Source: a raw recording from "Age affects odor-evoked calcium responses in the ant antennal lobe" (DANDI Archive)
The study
The authors image odour responses in the antennal lobe of living clonal raider ants (Ooceraea biroi) and ask whether odour coding differs between young, nurse-like ants (about two weeks old) and older, forager-like ants (about two months old). Ants receive five general odorants, two alarm pheromones or paraffin oil solvent.

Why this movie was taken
It is one of many recordings across ants, ages, odours and two concentrations (3% and 48%), not chosen for what it shows. This is a 60-day-old worker given 48% isopropanol, a general odorant, triggered from 2.4 to 7.4 s. GCaMP6s (brighter when calcium rises) is in Orco-positive olfactory sensory neurons, whose axons end in glomeruli. Two-photon, right antennal lobe; up is lateral, right is anterior, though the picture may be rotated or mirrored. Top row: mean of 4 planes 25-70 µm deep; bottom: 4 planes 85-130 µm deep; other depths are missed. Left: fluorescence, contrast set per row. Right: dF/F against the first 3 volumes, smoothed (dark grey none, brighter a rise, black a fall). 40 volumes, 1.21 s apart, 0-47.18 s; 0.385 µm per pixel. Aligned in x and y only: depth shifts can cause flicker or mottling, and bleaching, slow dimming.

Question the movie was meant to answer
Does calcium in the glomeruli change around the isopropanol stimulus in this older ant, and if so where, when and for how long?

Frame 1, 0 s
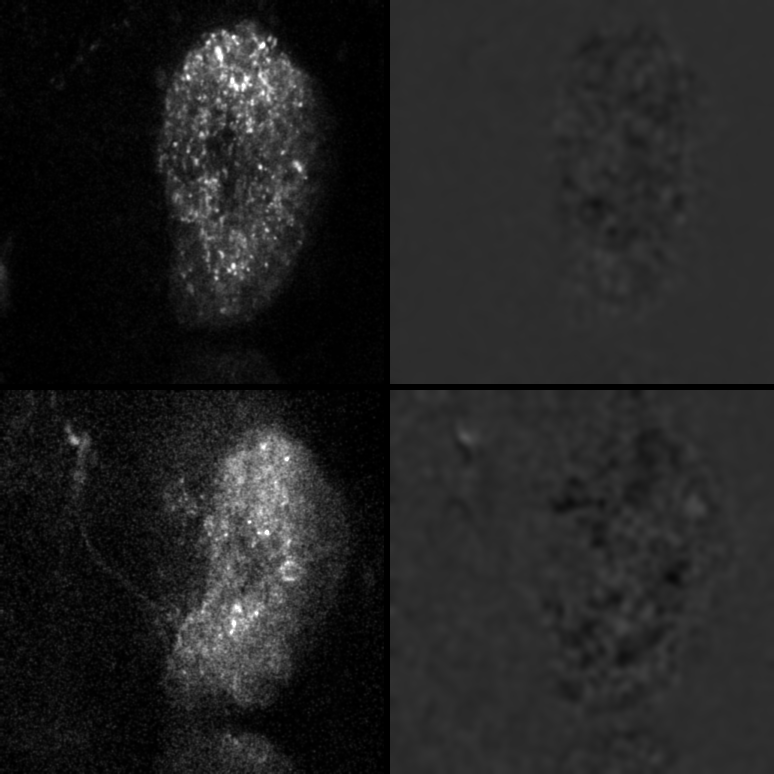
The right antennal lobe, the ant's first odour-processing centre, is at rest, with isopropanol not due until 2.4 s. Olfactory sensory neurons in the antenna detect odours through receptor channels built from a tuning receptor plus Orco. In insects generally, axons of neurons sharing a receptor converge on one glomerulus, where they contact projection neurons and local interneurons; clonal raider ants have roughly 500 glomeruli. When these neurons fire, calcium enters their terminals, so GCaMP6s here reports sensory input to the lobe, not its output.

Resting GCaMP6s already outlines the packed axon terminals. The shallower planes are full of bright puncta, probably axon swellings or clumped indicator, while the deeper planes look more diffuse and include one ring-like profile that may be a glomerulus rim. A thin labelled process curves toward the lobe at depth; its identity is unclear. Bright resting spots need not be active ones.

The dF/F maps show no discrete, glomerulus-sized rise. Their faint dark mottling, stronger at depth, fits noise and small depth shifts, and this volume is itself part of the baseline, so it must lie near zero. The test is whether isopropanol, at this high concentration, recruits particular glomeruli in this forager-aged worker, and for how long.

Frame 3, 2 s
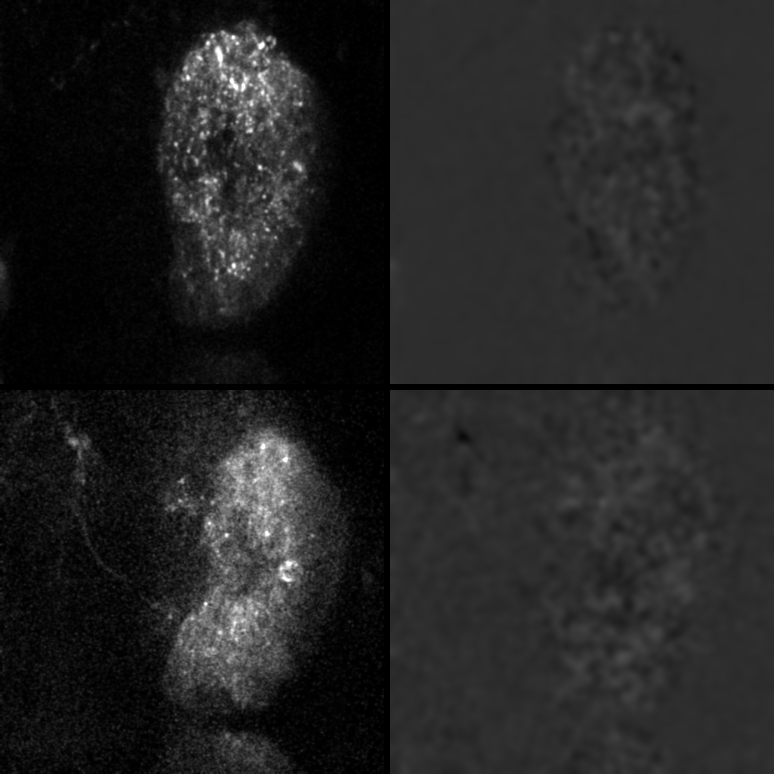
The lobe shows no clear odour response yet, as expected: this volume falls right at the valve trigger (about 2.4 s), and isopropanol still has to reach the antenna, open receptor channels and drive spikes to the axon terminals. At shallow depths, the same resting puncta persist and dF/F stays near zero.

At depth, the mottling goes from slightly negative to slightly positive without forming a discrete glomerulus-sized patch. The ring-like profile looks brighter than at 0 s, when its site was a dark spot in dF/F. But bright puncta in the medial part of the deep lobe fade over the same interval, and the tip of the thin process outside the lobe swings from positive to negative. Such opposing changes before odour can act suggest that the tissue moved slightly in depth, though spontaneous firing at the ring cannot be excluded.

Because this volume also belongs to the baseline, any very early response would be partly subtracted.

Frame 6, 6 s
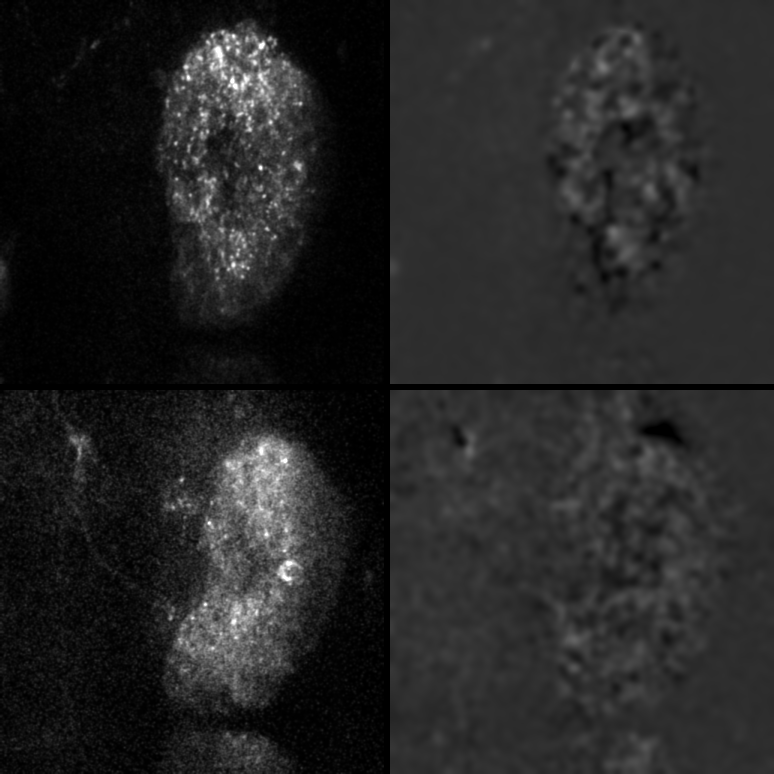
Isopropanol has been on for about 3.6 s, and sensory terminals near the posterior-lateral end of the shallow lobe may now be receiving odour-driven input. Their signal is still flat at 3.6 s, then rises by about 22% at 5 s and a third at 6 s. The gain is compact, with weaker gains just medial to it and near the lateral tip. Neurons sharing a receptor could produce this by firing into one or a few glomeruli, once odour has reached the antenna. A patch near the medial end of the shallow lobe also rises, but it has a dark border and its puncta change pattern, so terminals moving into focus could explain it equally well.

Movement is certainly present. The deep lobe's lateral margin gains a growing black crescent beside brighter tissue, and the thin process outside the lobe shows a dark-bright pair as its shaft fades, the signs of displaced structures rather than inhibited neurons. Mottling of both signs strengthens in the shallow lobe. The lobe as a whole gains 3-4%, but faint tissue posterior to it gains proportionally more, so that broad rise is not specific to glomeruli.

If calcium drives a site, it should decay after the odour ends at 7.4 s; a shift would more likely persist or drift.

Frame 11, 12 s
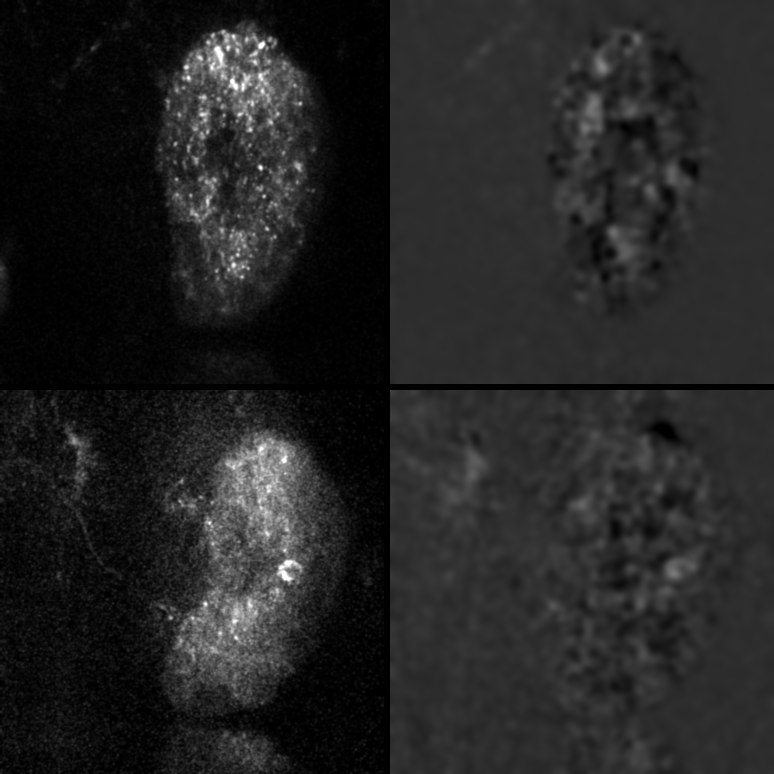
Sensory terminals at the posterior-lateral end of the shallow lobe now show the likeliest isopropanol response in this ant. Their signal peaks about 60% above baseline at 8.5 s, a second after the odour ends, then falls to about 40% by 10-12 s, as expected of slow GCaMP6s with some odour lingering. The peak site measures about 6 by 11 µm, small enough to be one or two glomeruli. A second isopropanol recording from this ant brightens and decays in the same region, while a propionic acid recording from her does not, which favours odour-driven input over chance displacement. An elongated patch just medial to it peaks near 35% at 10 s, but did not repeat in that second recording, so its cause is less certain.

The medial patch fails the test set earlier: nearly 5 s after the odour it is still there at similar strength, with its dark border, so displaced terminals are likelier. The deep ring-like profile is about 20% up through 12 s, but its climb began before odour could act. Late odour or spontaneous input is possible there.

Movement still inflates these values: mottling of both signs is strong at 7-8 s, the lateral black crescent persists, and the thin process brightens at its tip, then fades by 12 s.

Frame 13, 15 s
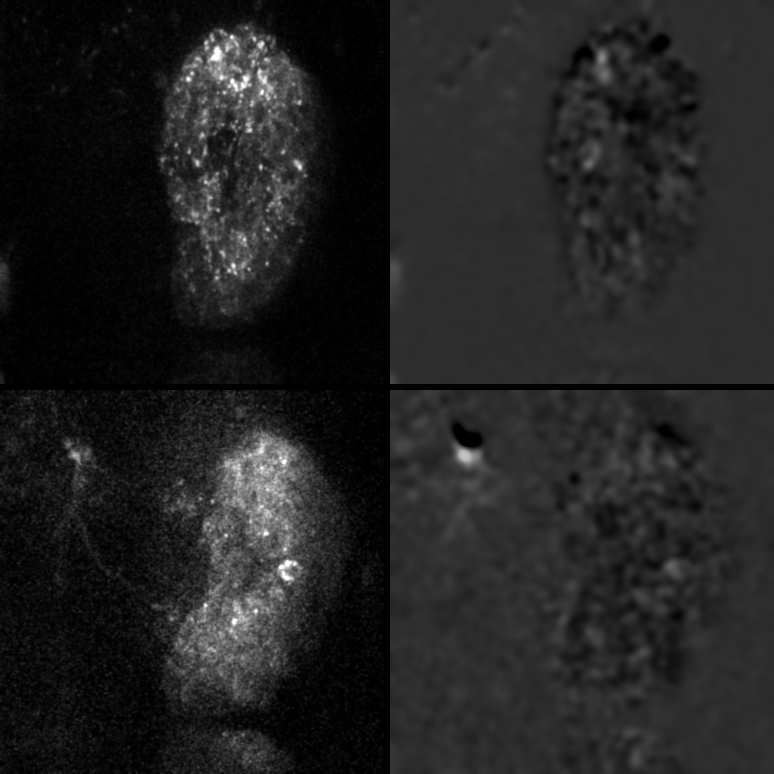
The lobe moves between 12 and 15 s, and this helps separate displaced terminals from a lasting calcium rise. The posterior-lateral shallow site dips to about 20% above baseline at 13 s but is back above 30% at 15 s, while its surroundings change. A response to isopropanol that ended 7 s ago could linger this long with GCaMP6s, although some of the swing is probably focus.

The medial shallow patch, still present at 13 s, has mostly broken up by 15 s, and the elongated patch beside the posterior-lateral site falls from about 26% to a few per cent. Such abrupt losses are faster than GCaMP6s usually decays and coincide with the movement, supporting a focus change over clearing calcium at those two places. New dark spots also appear along the lateral margin, puncta rearrange, and the thin posterior fibre turns from faintly positive to negative.

At depth, by 13 s the tip of the process posterior to the lobe has shifted medially, leaving a sharp loss beside a sharp gain. By 15 s a second branch is visible below it, probably because a different depth is now being sampled. At the deep ring, dF/F weakens but remains positive; late or spontaneous sensory input there is possible but unproven.

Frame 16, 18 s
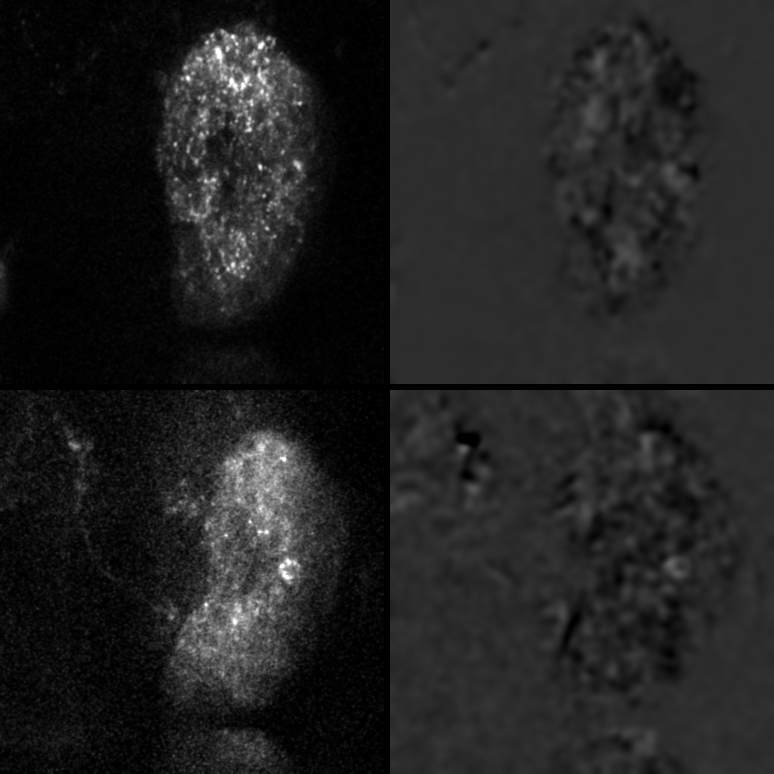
The posterior-lateral terminals of the shallow lobe keep a fading signal, more than 10 s after odour offset. The site holds about 30% above baseline at 16-17 s and drops to about 15% by 18 s. That fits the tail of an isopropanol response, although the last step is steep and comes as the tissue partly settles back from the 15 s displacement.

The process posterior to the deep lobe loses its second branch by 16 s, and its strong loss-gain pair shrinks, as expected if the earlier depth is being sampled again. A narrow dark streak at the posterior edge of the deep lobe is clear at 16 s, weak at 17 s and back at 18 s. This thin, flickering line fits an edge moving through focus better than inhibited sensory neurons.

The medial shallow patch faintly re-forms by 18 s with no odour being delivered, as does the elongated patch beside the posterior-lateral site, evidence that both follow tissue position. The deep ring remains the most persistent positive site at depth, and by 18 s its gain itself traces a ring. Sustained calcium in rim terminals is possible, but a slight focus change in this bright structure would look similar.

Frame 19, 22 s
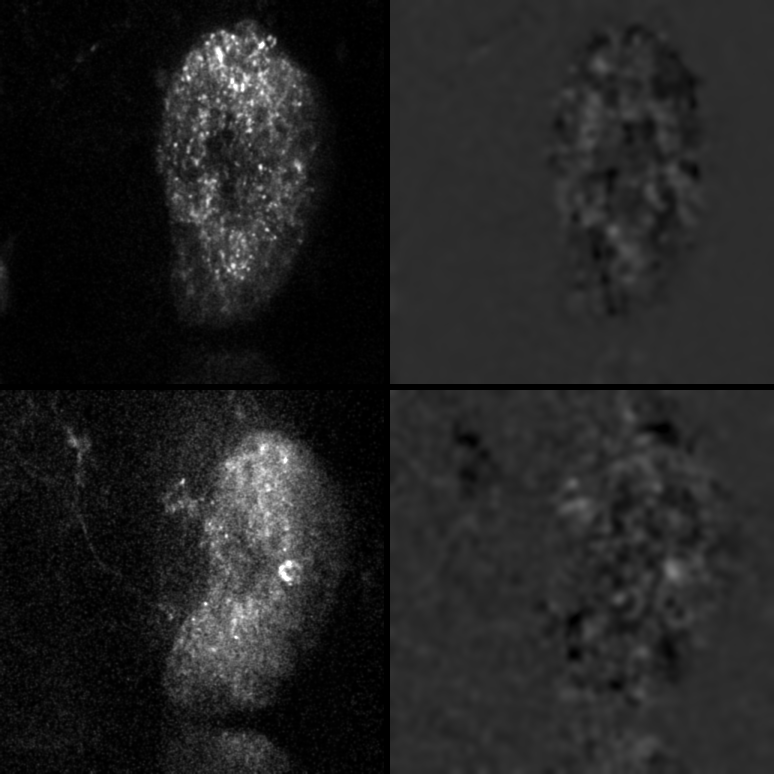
The probable isopropanol response in the posterior-lateral shallow terminals has shrunk to about 20% above baseline at 19-22 s, more than 14 s after odour offset, and the lobe shows no new activity that can be tied to the odour. The two clearest gains are now at deep structures that change appearance as the tissue moves. At the deep ring, the ring-shaped gain fills into a compact spot by 21 s and stays that way at 22 s, while the rim is brightest on its posterior side. Sustained calcium in its terminals could raise the signal, but a slightly different depth being sampled could too.

A branched, labelled cluster just outside the deep lobe's posterior edge also brightens at 21-22 s. Meanwhile the process farther posterior loses much of its loss-gain pattern, and the dark streak along the lobe edge breaks into spots. These nearby, simultaneous changes fit continued tissue drift better than sensory firing, though spontaneous activity in the cluster is possible.

Among the shallow terminals, the medial patch persists weakly but changes shape, still without decaying like an odour response.

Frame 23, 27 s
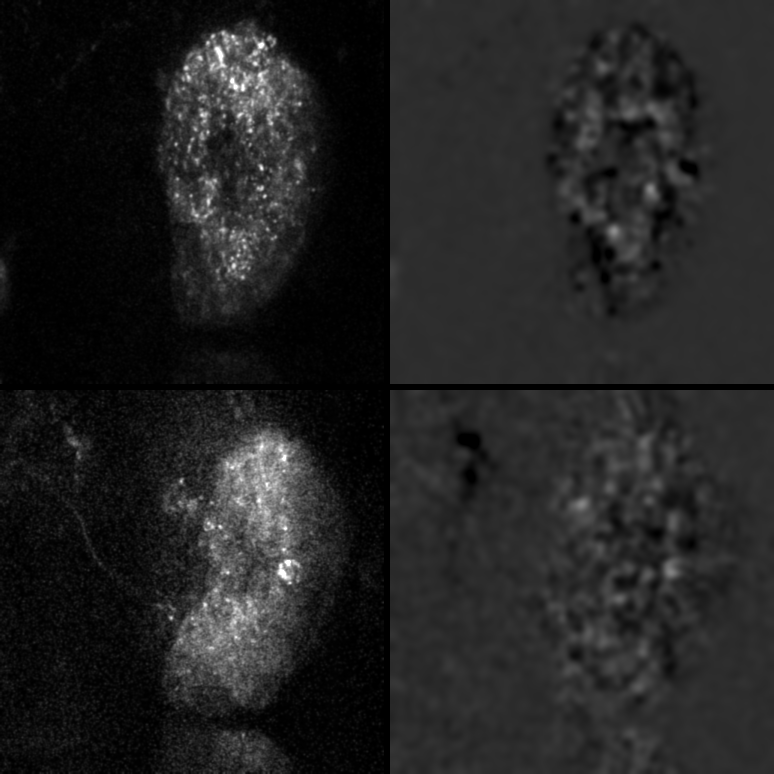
Movement now dominates the antennal lobe's signal, nearly 20 s after isopropanol ended. The shallow terminals' mottling strengthens in both directions at 24 s, collapses at 25 s and returns by 27 s. GCaMP6s generally decays too slowly for calcium to switch off across the lobe between volumes, so small depth shifts are more likely. The 24 s pattern also closely repeats the one seen at 8.5 s, with no odour present, so much of the mottling around the stimulus was probably displacement too. The medial patch rides on this flicker. The posterior-lateral site, which had faded, now wavers between about 10% and 23%, so its remaining tail can no longer be told from movement.

At depth, the movement looks uneven. The process posterior to the lobe fades toward its far end, where the loss deepens and lengthens, while its shaft nearer the lobe stays visible. Meanwhile the lateral black crescent shrinks almost to nothing. The tissue is probably tilting or deforming.

The gains at the deep ring and the posterior cluster persist, though the ring's becomes smaller by 27 s. Tonic calcium at either site remains possible, but neither gain follows the odour's timing.

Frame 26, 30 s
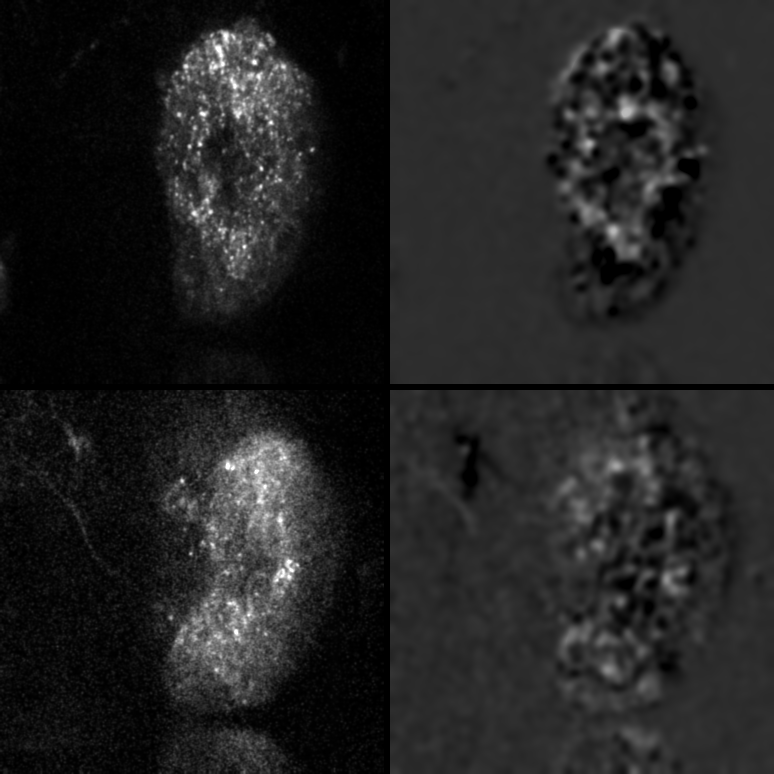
More than 22 s after isopropanol ended, the antennal lobe seems to be moving through the sampled depths again rather than answering the odour. From 28 to 30 s, gains and losses strengthen together among the shallow terminals, with the losses deepest toward the anterior and medial edges. Selective sensory firing would not readily produce both at once.

At depth, the ring-like profile starts breaking up at 29 s and is a cluster of separate puncta by 30 s. If it is a glomerulus with axon terminals in its outer shell, the plane has probably slid from its middle toward its cap, exposing terminals without any need for new calcium. Meanwhile, the posterior process loses its lobe-side end while a stretch farther out gains signal.

The medial deep lobe develops a broader, loop-like gain, as does its posterior-lateral part. Late or spontaneous input is possible there, but both strengthen along with this displacement and neither follows the odour's timing.

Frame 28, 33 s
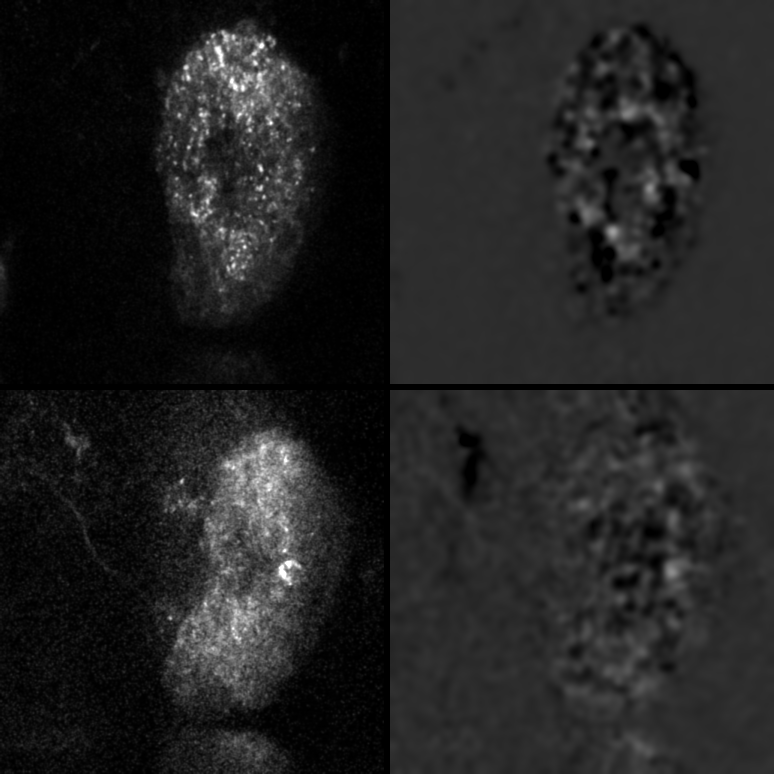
The antennal lobe is settling back toward an earlier depth, 25 s after isopropanol ended, and this reversal supports movement over late odour input. The deep lobe holds its displaced pattern through 31 s. Then, within a single volume, the ring-like profile re-forms from separate puncta, as expected if the plane slid back from the glomerulus's cap toward its middle.

The loop-like medial gain and the posterior-lateral gain largely collapse in that same step, and the cluster outside the lobe's posterior edge dims. Falling calcium could contribute, but ending together with the ring's redrawing makes late sensory firing at these sites less likely. The gain along the posterior process also vanishes, while the deep loss at its far end remains, so the return is incomplete or the tissue has deformed.

Among the shallow terminals, mixed gains and losses weaken but persist. The ring keeps a small positive spot, so tonic calcium there remains possible, though unlinked to the odour.

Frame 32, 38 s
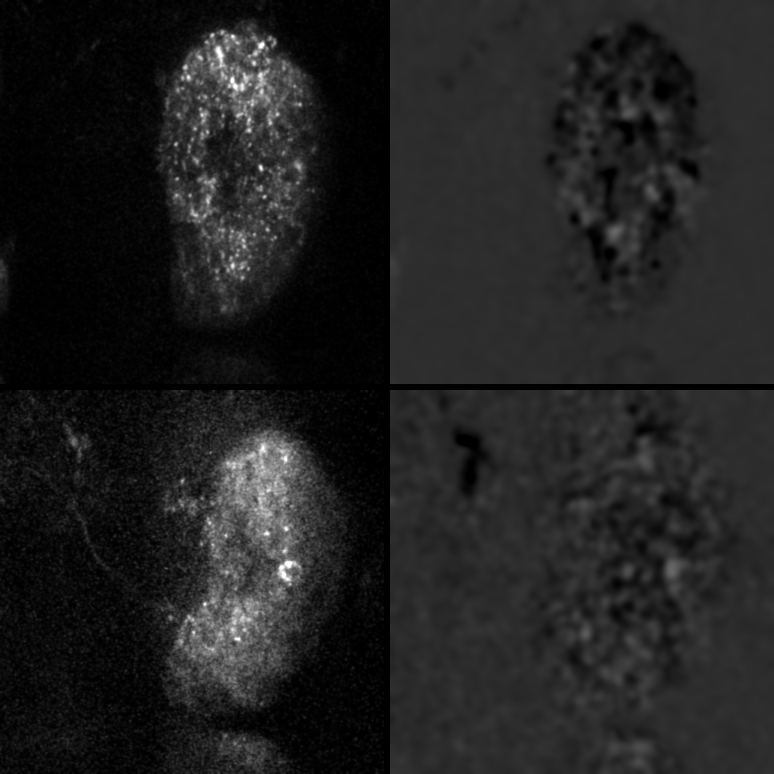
The antennal lobe is back near its resting appearance 30 s after isopropanol ended, with no new glomerulus-sized calcium rise. The posterior-lateral shallow site, the one place with a probable odour response, is back near baseline by 35-38 s. The process posterior to the deep lobe alternates between volumes: its shaft reaches the lobe edge at 34 s, is cut short at 35 s, and reaches farther again by 36 and 38 s. An axon cannot retract and regrow this fast, so small depth movements are bringing it in and out of the sampled planes. The persistent loss at its far end shows that the return is incomplete.

The deep ring keeps its C shape, brightest on the posterior side, while its gain narrows and weakens but stays positive, so tonic calcium there remains possible.

Among the shallow terminals, gains fade and a broader, mild loss spreads, mostly laterally, by 36-38 s. Bleaching plus residual displacement probably explains this; a fall in resting calcium cannot be excluded, but selective odour inhibition would be expected nearer the stimulus.

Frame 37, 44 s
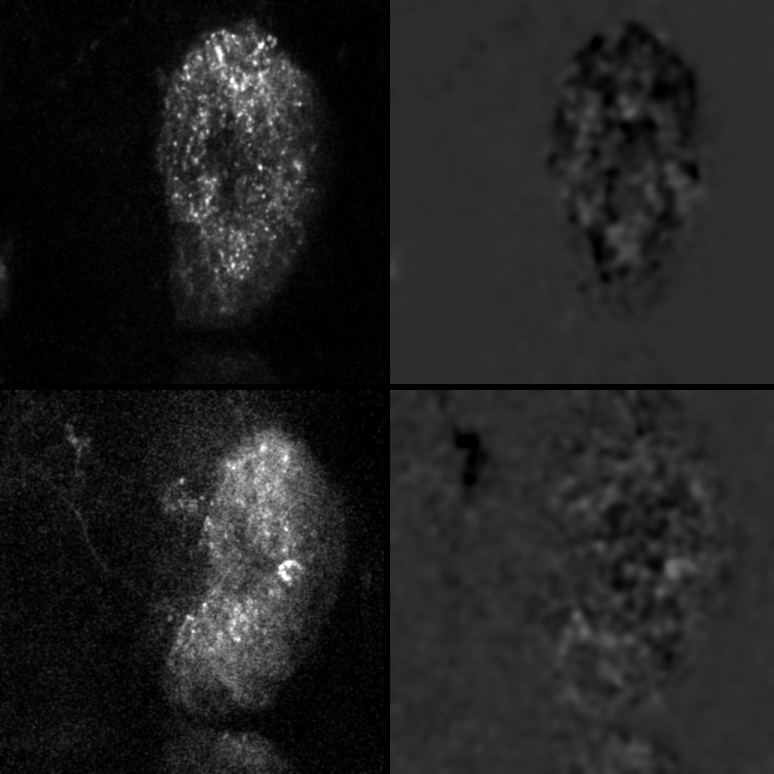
The antennal lobe shows no new odour-linked activity through 44 s, more than 36 s after isopropanol ended; what changes is mainly which terminals lie in the sampled planes. The posterior-lateral shallow site stays at baseline. In the posterior-medial deep lobe, a small gain builds to a peak at 41 s, then spreads into a faint loop by 44 s. This resembles the loop-like medial gain seen near 30 s during displacement, so a glomerulus edge may again be sliding into focus. A brief burst of spontaneous sensory input could also produce the peak, because the match with other movement is only partial: the middle of the posterior process dims at 41 and 44 s but brightens at 42 s, when the gain persists.

The deep ring keeps its C shape while its gain broadens slightly, so there is no new sign of what holds it up. Among the shallow terminals, the mostly lateral loss persists with little change, consistent with bleaching plus residual displacement rather than newly reduced firing.

